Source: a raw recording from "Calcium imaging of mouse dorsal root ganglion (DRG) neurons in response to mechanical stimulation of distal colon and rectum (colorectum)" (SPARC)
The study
The authors image whole dorsal root ganglia (DRGs, T12 to S1), ex vivo and still connected to the colorectum, during mechanical (distension, mucosal shear) and chemical stimulation, to characterise colorectal afferents and locate them among the ganglia.

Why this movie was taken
It is one of many recordings, not chosen for its content and possibly uneventful. It shows the L2 DRG of an 18-week male mouse, zymosan group. The file name indicates mucosal shear (fluid flow along the colorectal lining); onset times are not recorded. VGLUT2 sensory neurons express the calcium sensor GCaMP6f (brighter when calcium rises); only a small share of a ganglion's neurons serve the colon. Widefield. Top: fluorescence as deposited, reduced in size. Bottom: same field, aligned, showing each spot's rise over baseline relative to its surroundings (black none, white 9%), lightly smoothed in space and time, one contrast throughout. It hides field-wide changes; focus shifts, movement or drifting debris can also light it up, and rings or crescents appearing when tissue shifts are probably dust on the optics. 175 frames, about 35 s (timing inferred from this mouse's other recordings), one frame in 12 kept, so brief events can be missed. Scale not recorded.

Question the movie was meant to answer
Do any neurons in this ganglion change calcium during mucosal shear of the colorectum, and if so, which and when?

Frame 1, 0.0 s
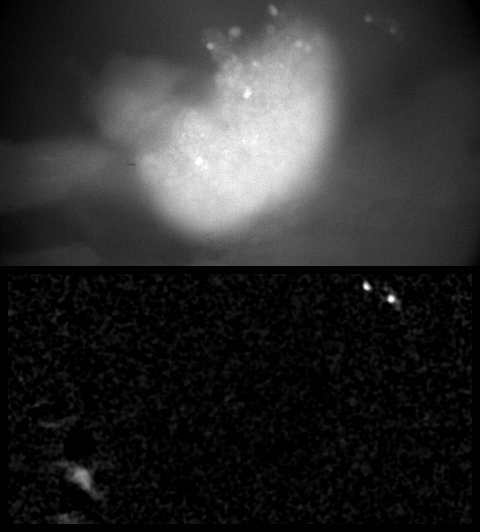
The L2 dorsal root ganglion houses the cell bodies of pseudounipolar sensory neurons, each wrapped by satellite glia and sending one axon branch to the periphery and one to the spinal cord. A few of these neurons innervate the colorectum, at this level mainly via the lumbar splanchnic nerves. Flow along the mucosa should deform their endings, open mechanically gated channels and fire spikes; when spikes reach the soma, calcium enters through voltage-gated channels and GCaMP6f brightens within a fraction of a second, then fades more slowly. Zymosan is commonly used to inflame the colon and sensitise such afferents, but one recording cannot test that.

The ganglion's neurons now appear quiet: the dense, crescent-shaped ganglion shows no soma-sized rise over baseline. Several somata are bright in the raw fluorescence without such a rise, so they probably hold more sensor or have high resting calcium, perhaps from damage. The two strong rises coincide with small, faint round bodies lying beyond the ganglion's edge. These could be detached cells with raised calcium or drifting debris, and one frame cannot decide. The diffuse rise beside the blurred, nerve-like tissue is larger than a soma and probably reflects movement. Whether shear has begun is unknown.

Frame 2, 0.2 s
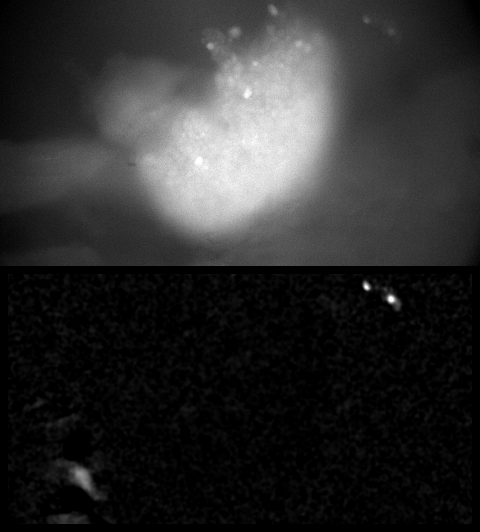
The ganglion's neurons remain quiet. No soma within the packed cell-body region rises above its baseline, and the few bright somata keep their brightness and position, which fits high resting calcium or more sensor better than ongoing firing. GCaMP6f can brighten within this interval, so a strong burst would probably have begun to show. A weak response, or one hidden by scattered light deep in the ganglion, could still be missed.

The two small bodies beyond the edge have shifted slightly together while the ganglion's somata stayed put, and they look no brighter in the raw fluorescence. This favours loose cells or debris moving in the bath or on slack tissue over a calcium response, though it does not rule out raised calcium in them. The rise beside the nerve-like tissue has spread slightly into a streak along its margin, as expected if that tissue is moving or changing focus. Nothing here shows a shear response.

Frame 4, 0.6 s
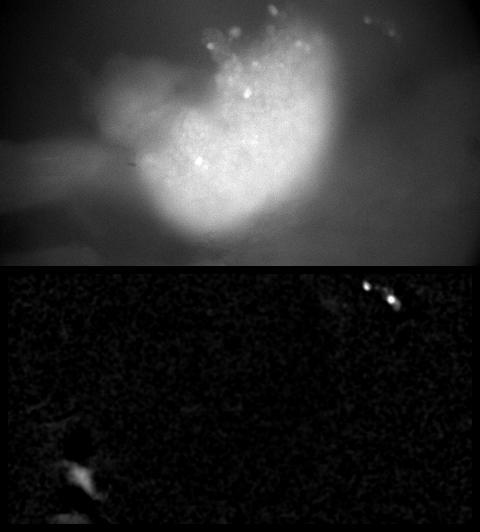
The ganglion still shows no detectable calcium response. No soma rises above its baseline, and the brightest somata stay steady over these 0.4 s. Strong firing in a neuron near the surface would probably have lifted GCaMP6f by now, so either shear has not begun, it is not driving the neurons in view, or the responding neurons fire too weakly or lie too deep to detect.

The two small bodies beyond the ganglion's edge keep a nearly constant rise, with neither the growth of a new calcium transient nor a clear decay. That fits bodies sitting where the baseline was darker, though sustained high calcium in detached cells remains possible. The broad rise beside the nerve-like tissue dims slightly and its streaks reshape along the tissue margins, which fits slight movement or defocus better than axonal activity.

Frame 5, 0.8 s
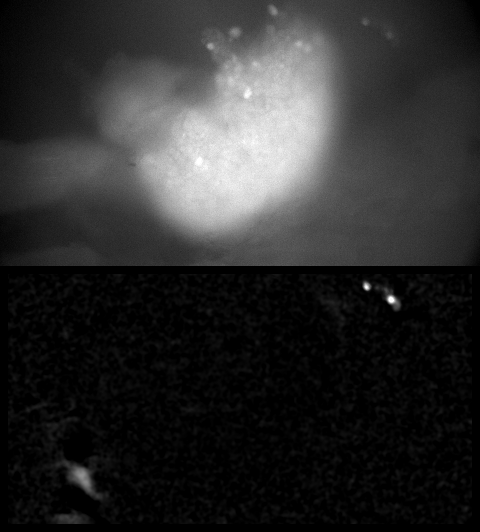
The ganglion's neurons stay quiet. No soma-sized rise appears among the packed cell bodies, and the brightest somata hold their place and intensity, so there is still no sign that shear-evoked spikes are reaching somata in view. A faint, arc-like rise follows the ganglion's outer margin near the end closest to the small bodies. It is barely above the background flicker and traces the edge rather than a cell, so it probably reflects slight tissue movement.

The two small bodies beyond the edge have moved together toward the ganglion in the raw fluorescence, while its somata have not, and they look slightly fainter. This strengthens the case for loose cells or debris, perhaps held on a shared strand of slack tissue and nudged by bath flow. Their steady spots in the time-smoothed map lag that motion, so they are not evidence of sustained calcium. The rise beside the nerve-like tissue is essentially unchanged, and only its faint margin streaks reshape.

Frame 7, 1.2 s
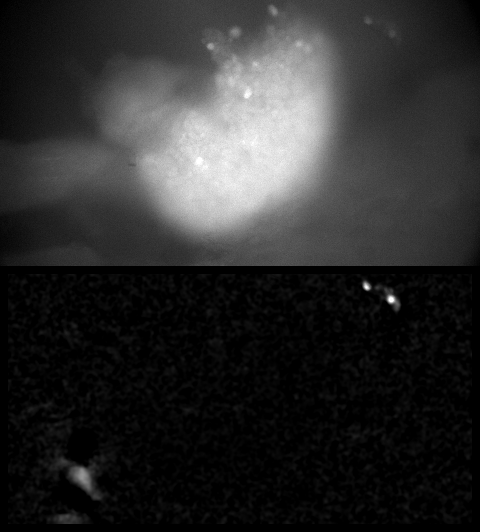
The ganglion's neurons remain quiet: no soma among the packed cell bodies rises above its baseline, and the few bright ones hold steady. After 1.2 s there is still no sign of shear-driven firing, but with the onset unknown this could simply be a resting period before the stimulus.

The two small bodies beyond the edge have swung back away from the ganglion, with most of the return done by 1.0 s, and they kept their spacing while the somata stayed still. Reversing together suggests that they are held on a shared strand or flap of slack tissue that rocks with bath flow or preparation movement, rather than drifting freely. Their spots in the map stay nearly constant, so nothing indicates a new calcium rise in them.

The faint arc along the ganglion's outer margin has faded, as expected for a brief edge shift or flicker rather than a cell's response. The rise beside the nerve-like tissue is essentially unchanged.

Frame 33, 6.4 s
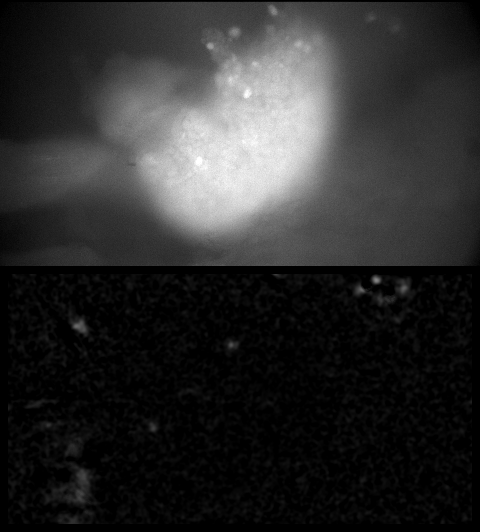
Two neurons in the ganglion have probably raised their calcium. In the cluster along the ganglion's concave margin, one soma begins to brighten at about 2 s and climbs over roughly 4 s to about 4% above its surroundings in the raw fluorescence. Such a slow climb suggests calcium building up under repeated spikes, or a slow release or focus change, rather than one burst. The rise is compact, sits on a resolvable cell and starts while the tissue is still calm, so movement explains it poorly. Without a stimulus record it could be spontaneous or driven by shear.

A second soma, at the ganglion's margin near the nerve-like tissue, has been brightening since about 5.4–5.6 s and is still climbing. Its start coincides with a mechanical disturbance: at about 5.4 s the ganglion begins to shift slightly, the two outside bodies swing farther and blur, and the rise beside the nerve-like tissue breaks up. This could be a neuron answering the onset of flow, or a focus change caused by the same shift. The irregular patch outside the ganglion, beyond the blurred tissue, probably reflects movement or debris. Other somata stay quiet.

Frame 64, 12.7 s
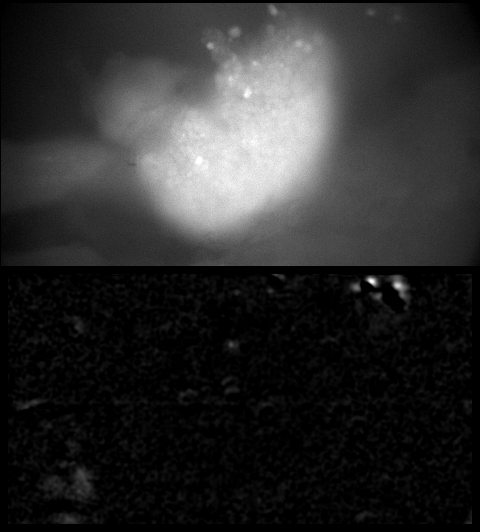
The neuron near the nerve-like tissue gives the strongest soma-sized rise in the ganglion so far. It climbs to a peak of about 5% over its surroundings at 7.2–8 s, briefly exceeding the concave-margin neuron, then falls to about a third of its peak by 9.7 s. A smaller second rise at about 10–11 s overlaps a jolt of the tissue and is less secure, and the cell is back at baseline by about 12.5 s. A rise over 2 s and a fall over a few more fit a burst of firing followed by calcium clearance. Its start with the tissue disturbance also fits a mucosal ending that fires at flow onset and then adapts, though a movement-induced focus change remains possible.

The concave-margin neuron behaves differently, holding its calcium near its plateau throughout. GCaMP6f would usually fade noticeably after a single burst, so this cell is probably firing repeatedly or clearing calcium slowly. Its bright neighbours do not rise with it.

The ganglion stays displaced and is jolted hardest near 8.6 and 10.5 s, when crescents, probably dust patterns, light up across its interior. The two outside bodies rock together, mostly over roughly 1–1.3 s in the later part of this interval, and swing by up to about three soma widths. Pulsatile flow could drive this, and their changing rises reflect displacement rather than calcium.

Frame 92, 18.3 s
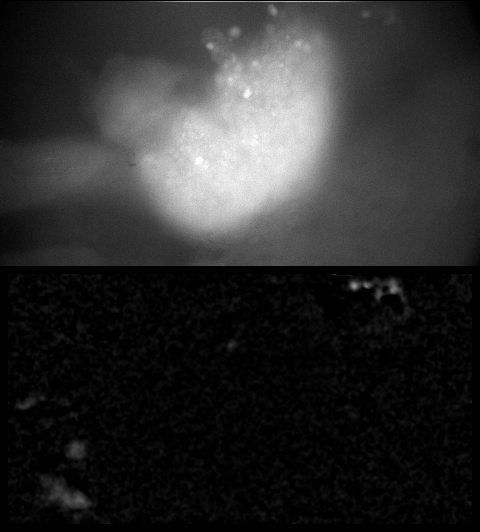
The concave-margin neuron is coming down slowly from its calcium rise. It holds its plateau until about 15 s and has lost roughly a quarter to a third of it by 18.3 s. If the rise is calcium, the cell has probably slowed its firing, with membrane pumps and internal stores now removing calcium slightly faster than it enters. It has been raised for more than 16 s, which suggests sustained or repeated firing. In other work, colonic mucosal afferents are generally silent at rest and fire only a brief burst to light stroking of the mucosa (PMC6288476), so such a long rise is not the expected signature of that class. A focus contribution remains possible, because the ganglion settles back near its starting position by about 15.5 s, close to when the decline begins, and the interior crescents disappear.

The neuron near the nerve-like tissue stays at baseline although the rocking continues. If it answered the start of the disturbance, it did not keep answering. No other soma joins in. The compact patch outside the ganglion, beyond the blurred nerve-like tissue, has no resolvable cell beneath it, so displaced tissue or debris is likelier than a neuron. The two outside bodies keep rocking together, with a period close to 1 s.

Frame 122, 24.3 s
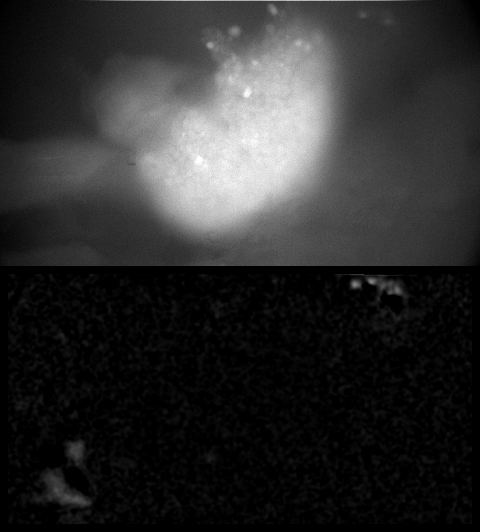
The concave-margin neuron has almost returned to baseline after a long, gradual decline. Its signal is still about a third of the plateau near 22–23 s and sinks into the background at about 24 s. The decline proceeds without a matching step in the ganglion's position, which favours slow calcium clearance or dwindling firing over a sudden focus change, although slow refocusing could look similar.

A third neuron is now weakly active. A soma-sized rise within the packed cell bodies toward the convex margin starts at about 22.2 s, is strongest at about 23–24 s at 1–2% above its surroundings, and is fading at 24.3 s. It keeps its place while the two outside bodies swing through their cycles. In another recording of this same ganglion, focused slightly differently, a compact soma at the matching place brightens several times in 35 s, including before any strong tissue movement. That makes this more likely a real, recurrently active neuron seen here out of focus or through scatter than a focus artefact, and it suggests spontaneous firing. It starts as the concave-margin cell finishes and long after the strong motion began, so the active cells share no common onset.

The outside bodies and patches still reshape with the motion, as expected for displacement.

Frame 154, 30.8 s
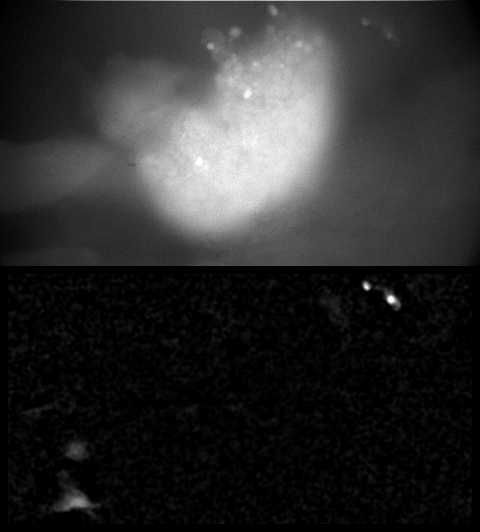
The ganglion's neurons return to apparent rest, and then the tissue does too. The concave-margin neuron's last trace of raised calcium is gone by about 25.5 s, and it does not restart. The convex-margin neuron's weak rise also ends at about 25.5 s, after roughly 3 s, as expected for a short burst of firing in a cell blurred by depth or scatter.

The strong rocking stops at about 28 s. The two outside bodies go from swings of several soma widths to small shifts and look sharper and closer to where they started, so their compact rises reflect this return rather than new calcium entry. If the rocking came from flow through the colorectum, this would mark the flow stopping, but the movie does not record the pump. No soma brightens when the motion stops, so there is no sign of an off-response.

A diffuse rise at the ganglion's outer margin, near the end closest to the two bodies, comes and goes between about 28.2 and 30.8 s. It is broader than a soma, has no distinct cell beneath it and lies where the faint arc appeared at 0.8 s, so edge movement is likelier than firing. No group of neurons shows a shared response to shear.

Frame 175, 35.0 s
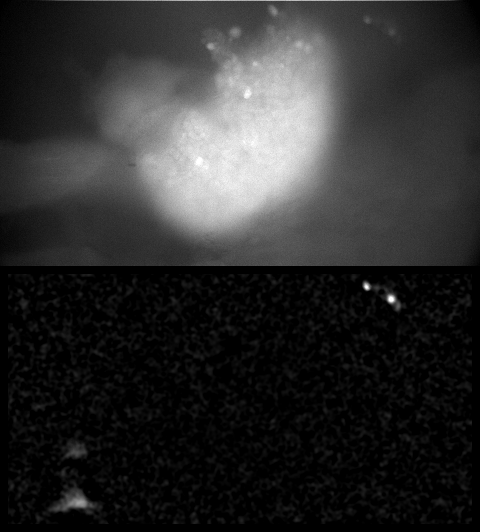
The ganglion's neurons end the recording at apparent rest. None of the three candidate cells shows a rise in these last frames, and no other soma brightens, so there is no sign of resumed firing in the roughly 7 s since the strong rocking stopped. The finer grain across the map at 35.0 s is probably only weaker time-smoothing at the end of the recording.

The diffuse rise at the ganglion's outer margin fades at about 32.5 s, returns by 33.8 s and weakens again by 34.4 s without resolving into a cell. Its coming and going supports slow edge or focus movement over neuronal calcium. The two outside bodies shift slightly together while their map rises barely change, so they still look like passively moving cells or debris.

Overall, three neurons probably changed calcium at different times: one in the concave-margin cluster from about 2 to 24–25 s, one near the nerve-like tissue from about 5.5 to 12 s, peaking at 7–8 s, and, more weakly, one toward the convex margin from about 22 to 25.5 s. Only the second starts with the tissue disturbance, so it is the best candidate for a shear response. Without stimulus timing or a repeat, none can be assigned to shear, and most neurons in view showed no detectable response.

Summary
The L2 ganglion holds the cell bodies of sensory neurons, a few of which probably serve the colorectum. Spikes arriving from their endings open voltage-gated calcium channels in the soma, and GCaMP6f reports the calcium. Most neurons here showed no detectable rise over 35 s, but three somata probably did, each at its own time. One in the concave-margin cluster climbed from about 2 s, held a plateau of about 4% over its surroundings from 6 to 15 s, then declined slowly and faded into the background at about 24–25 s. One near the nerve-like tissue rose from about 5.5 s, peaked at about 5% at 7–8 s, and was at baseline by about 12.5 s, with a less secure second bump at 10–11 s. One toward the convex margin rose by only 1–2%, from about 22 to 25.5 s.

The two bodies outside the ganglion moved together, like passive cells or debris. Small early rocking gave way at about 5.4 s to swings of several soma widths, mostly with a period of roughly 1–1.3 s, and these stopped at about 28 s. The ganglion itself was displaced mainly from about 5.4 to 15.5 s, with its hardest jolts near 8.6 and 10.5 s.

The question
The movie answers this only partly. Three neurons probably changed calcium, but whether shear drove any of them is not shown. The motion from about 5.4 to 28 s may mark flow: in the other shear recording of this ganglion the tissue also began to shift at about 5.4 s, whereas in two distension recordings the large shifts came later and in steps. If so, the neuron near the nerve-like tissue is the best shear candidate, because it started with the motion and then adapted, as a mucosal ending might. A focus change from the same shift could mimic this. The concave-margin neuron rose about 3 s before the motion, and the convex-margin neuron about 17 s after it began, so both look more like spontaneous activity. All three rose slowly, and none clearly meets the 3%-within-200-ms rise an earlier study of this kind used to mark a transient (PMC6513768). Few shear responders are expected here: mucosal afferents were about 4% of mechanosensitive afferents in the mouse splanchnic innervation (PMC6288476). Weak, deep or brief responses could have been missed.

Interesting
1. The preparation moved strongly for about 22 s and then settled, and one neuron's calcium rose as the motion began. This could be the shear period, with a neuron that fires at flow onset and adapts, or perfusion or handling that merely shifted focus. Confidence is high for the motion, moderate that this cell's rise is calcium and low that shear caused it. In the other shear recording, the matching place brightened near 34 s, long after the ganglion's strong jolts had ended, which favours a real neuron but also allows spontaneous firing. Logging the pump, repeating timed flow, and repeating it with the colorectum disconnected would separate these.

2. The concave-margin neuron stayed raised for more than 20 s, with a slow climb and slower decline. This could be sustained spontaneous firing (perhaps after inflammation), slow calcium clearance or partly a focus drift. Spontaneous calcium transients that lidocaine on the nerve silences have been imaged in mouse ganglia in an inflammatory pain model (PMC11017743). Confidence is moderate that it is calcium and low on mechanism. Nerve block, simultaneous electrical recording and saline controls would test it.

3. The convex-margin neuron was faint here, but in the other shear recording a compact soma at the matching place brightened at 0, about 9 and about 19 s. It could be a spontaneously bursting cell or one driven by something unrecorded. Confidence is moderate that it is the same neuron and low on cause. A long recording without stimulation would show whether it fires on its own.

